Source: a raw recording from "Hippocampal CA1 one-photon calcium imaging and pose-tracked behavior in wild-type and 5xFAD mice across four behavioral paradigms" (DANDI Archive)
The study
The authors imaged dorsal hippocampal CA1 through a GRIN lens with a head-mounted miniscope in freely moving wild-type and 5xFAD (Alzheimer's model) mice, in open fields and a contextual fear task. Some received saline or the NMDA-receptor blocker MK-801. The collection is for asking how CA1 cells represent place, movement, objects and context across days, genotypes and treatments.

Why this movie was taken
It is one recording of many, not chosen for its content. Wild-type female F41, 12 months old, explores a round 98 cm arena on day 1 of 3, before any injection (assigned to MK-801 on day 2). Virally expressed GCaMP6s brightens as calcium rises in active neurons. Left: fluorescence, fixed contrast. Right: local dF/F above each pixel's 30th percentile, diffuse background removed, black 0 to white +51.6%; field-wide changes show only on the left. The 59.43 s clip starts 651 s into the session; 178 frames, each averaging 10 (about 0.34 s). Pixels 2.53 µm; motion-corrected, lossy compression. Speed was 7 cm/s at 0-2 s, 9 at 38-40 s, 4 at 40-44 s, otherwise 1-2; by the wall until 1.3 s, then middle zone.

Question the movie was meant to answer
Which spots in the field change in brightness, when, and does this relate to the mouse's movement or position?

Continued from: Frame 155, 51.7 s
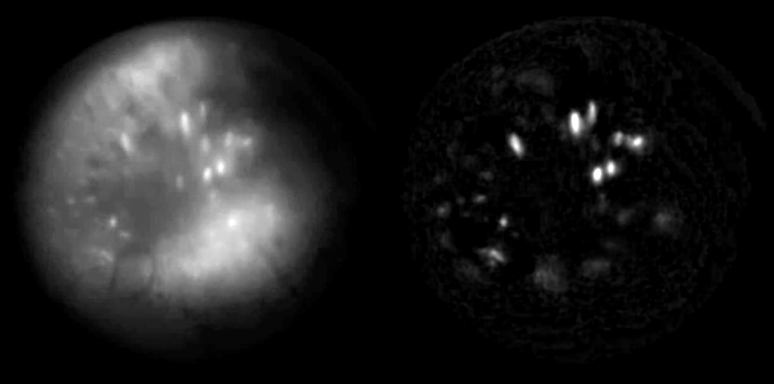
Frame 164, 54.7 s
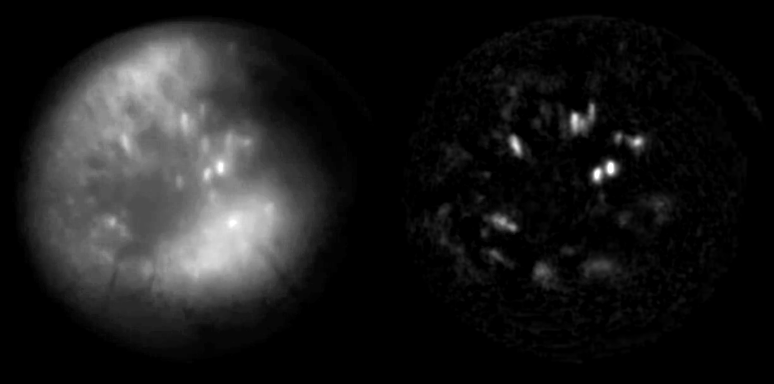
One of the two touching CA1 neurons fires a fresh burst while the mouse still creeps at 1-2 cm/s. The cell nearer the cluster, which had been dwindling, climbs from 51.7 s to the dF/F ceiling by 52.4 s, nearly doubling in raw fluorescence, and is still very bright at 54.7 s. Its partner shows no rise now and slowly shrinks, so immediate neighbours differ again. The signal in the gap beside the oval cell steps up in the same frames and persists as a separate lobe, so these two cells may share input.

The oval cell visibly leaves the ceiling from about 52.7 s. Its raw fluorescence has in fact been falling for several seconds and is below half its peak by 54.7 s, as calcium clearance outpaces any remaining spikes. The gap lobe rises as the oval falls, which makes another cell or dendrites likelier than spread light.

Near the vessels, a second peak appears beside the small bright cell by 54.4-54.7 s, joining it into a streak. It also rises in raw fluorescence, so another cell may be joining in, but the side-row spots blur together at about the same time, and a slight focus or tissue shift remains plausible.

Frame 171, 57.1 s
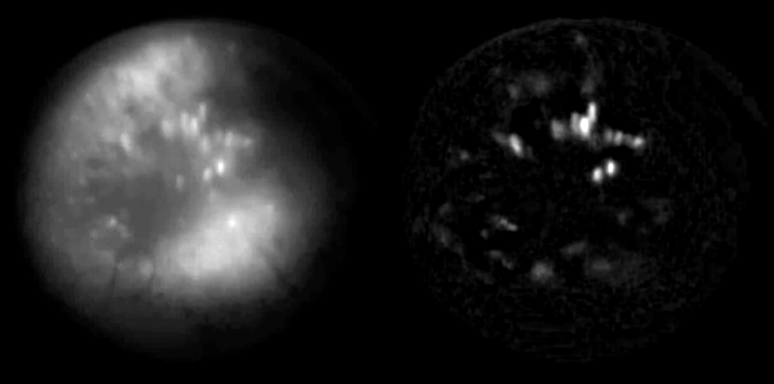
Firing now concentrates around the oval CA1 neuron while the mouse still creeps at 1-2 cm/s, so this recruitment again follows no recorded speed change. The signal in the gap between the oval cell and its slender neighbour grows from about 55.7 s and becomes a compact peak near the dF/F ceiling by 57.1 s, also in raw fluorescence. That sharp focus makes a separate neuron bursting likelier than dendrites or spread light, and the slender neighbour brightens alongside it.

On the oval cell's other side, a haze at 55.4 s sharpens into a distinct spot by 56.4 s. It lies where the lower of the two central spots shone at the start, while the upper one's site stays nearly dark, which supports the pair having been two neurons. One spot of the cluster row strengthens from 55.4-55.7 s. These three rises begin within about half a second, so shared input is plausible, but the gap neuron's climb lasts over a second and fits successive bursts better than one ripple.

The touching pair and the streak near the vessels dim, as calcium clearance outpaces their spiking. Diffuse signals near the field edge appear with rim brightening, so a slight tissue shift may contribute to those and to the extra spot splitting off the cluster row at 57.1 s.

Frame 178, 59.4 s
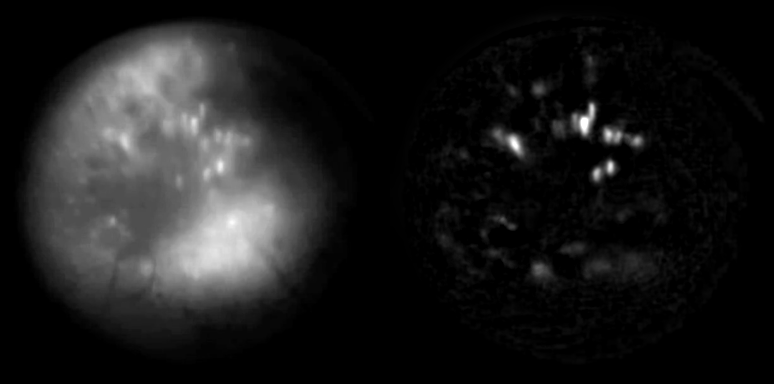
Firing shifts again among CA1 neurons while the mouse still creeps at 1-2 cm/s, so the clip ends with recruitment that needs no recorded speed change. At the cluster row's near end, a dim spot strengthens by 57.8 s, outshines its immediate neighbour by 58.4 s and holds. It keeps its place as the rim quietens, which makes a separate firing neuron likelier than tissue shift.

The curved group's partner cell, long declining, turns upward at about 57.1 s and is very bright by 59.4 s, also in raw fluorescence, suggesting renewed bursting. A hazier neighbour on its outer side brightens at about the same time, so shared input is possible.

The gap neuron beside the oval cell peaks at about 58 s and then shrinks slightly, while the touching pair keeps dimming as calcium clearance outpaces spiking. A haze nearer the field edge condenses into a compact spot, then fades, perhaps a defocused cell.

Across the clip, individual cells track neither speed nor rest simply, although raw fluorescence over the whole field rose with the one run; place tuning remains untestable without finer position data and repeated visits.

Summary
CA1 pyramidal neurons take in calcium when they fire, and GCaMP6s reports this as a fast rise and slow fade. Throughout the clip, activity is sparse and passes between small groups of cells, often with several onsets within a second. At 0-7 s a bright central pair fades as other cells join in. Around 12-17 s activity shifts toward the side row and a far cluster. One strong neuron reaches the display ceiling at about 20 s, fades, then fires again by 30.2 s among many cells recruited at 28-30 s. During the 38-40 s run a compact cell and a few others brighten, and raw fluorescence rises across the whole field. Two neurons begin firing as the mouse slows: the oval cell, and one that proves to be half of a touching pair. Both burst again at 43.5-45 s as the other half joins, then decline from about 46 s. The touching cells burst again separately, at 51.0 and 52.4 s. By 59.4 s the gap neuron, the cluster row and the curved group's partner cell dominate.

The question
The movie answers this partly. It clearly shows which spots change and when. The bright areas at 0.0, 17.5 and 35.3 s hardly overlap, and 45.3 s shares under a tenth with 35.3 s; only 45.3 and 59.4 s share much, about a quarter. Some cells return: the flattened cell fires from the dark near 15 and 26 s, and one oval site at 6, 11 and 37 s. Compact signals that also rise in raw fluorescence are most secure; in-plane shift is about a micrometre at most and cannot explain them. Diffuse patches may be neuropil, defocused cells or focus change.

The clearest link to movement is field-wide: raw fluorescence climbs about 14% from 37.3 to 40.6 s and outlasts the run, with a smaller rise of about 6% in the first 2.5 s. The number of raised spots also grows, from about 16 before the run to 23 at 42-44 s, then returns. Single cells are less consistent. Some brighten during the run or as it ends, but many strong onsets (18.8, 28-30, 52.4 s) occur at 1-2 cm/s. One run cannot separate cause from chance. Position is known only as wall or middle zone, without clear repeat visits, so place tuning is untested. In other work CA1 place cells keep encoding location during immobility [PMC13400744], so firing at low speed does not argue against it.

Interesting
1. Touching neurons rise about 0.7 s apart near 44-45 s, decline together, then burst again about a second apart. Neighbours may share some input yet keep independent tuning; a two-photon study found no relation between anatomical distance and place-field distance in CA1 [PMC12933062]. I am confident of the timing, but not of its cause. Source extraction with neuropil correction, then correlation against distance over the session, would test it.

2. The oval neuron sits at the dF/F ceiling for about ten seconds, but the ceiling hides two bursts, at 40-42 and 43.6-45 s, and a decline from about 46 s that takes nearly eight seconds to reach half. Brief events elsewhere halve in 1.3-1.7 s, so it probably kept firing at a falling rate; heavy calcium load or slow clearance could add to this. I am confident of the two bursts. Exact pose and the unclipped recording would help.

3. The field-wide rise could be neuropil and out-of-focus cells driven by movement, or partly head-motion effects. Field brightness also correlates positively with speed in four other clips of the dataset, one from the same mouse, but one nearly motionless mouse shows a larger swing, so running is not its only source. I am fairly confident of the association, not of its origin. Full-session regression on speed, with a calcium-insensitive reference channel, would separate them.

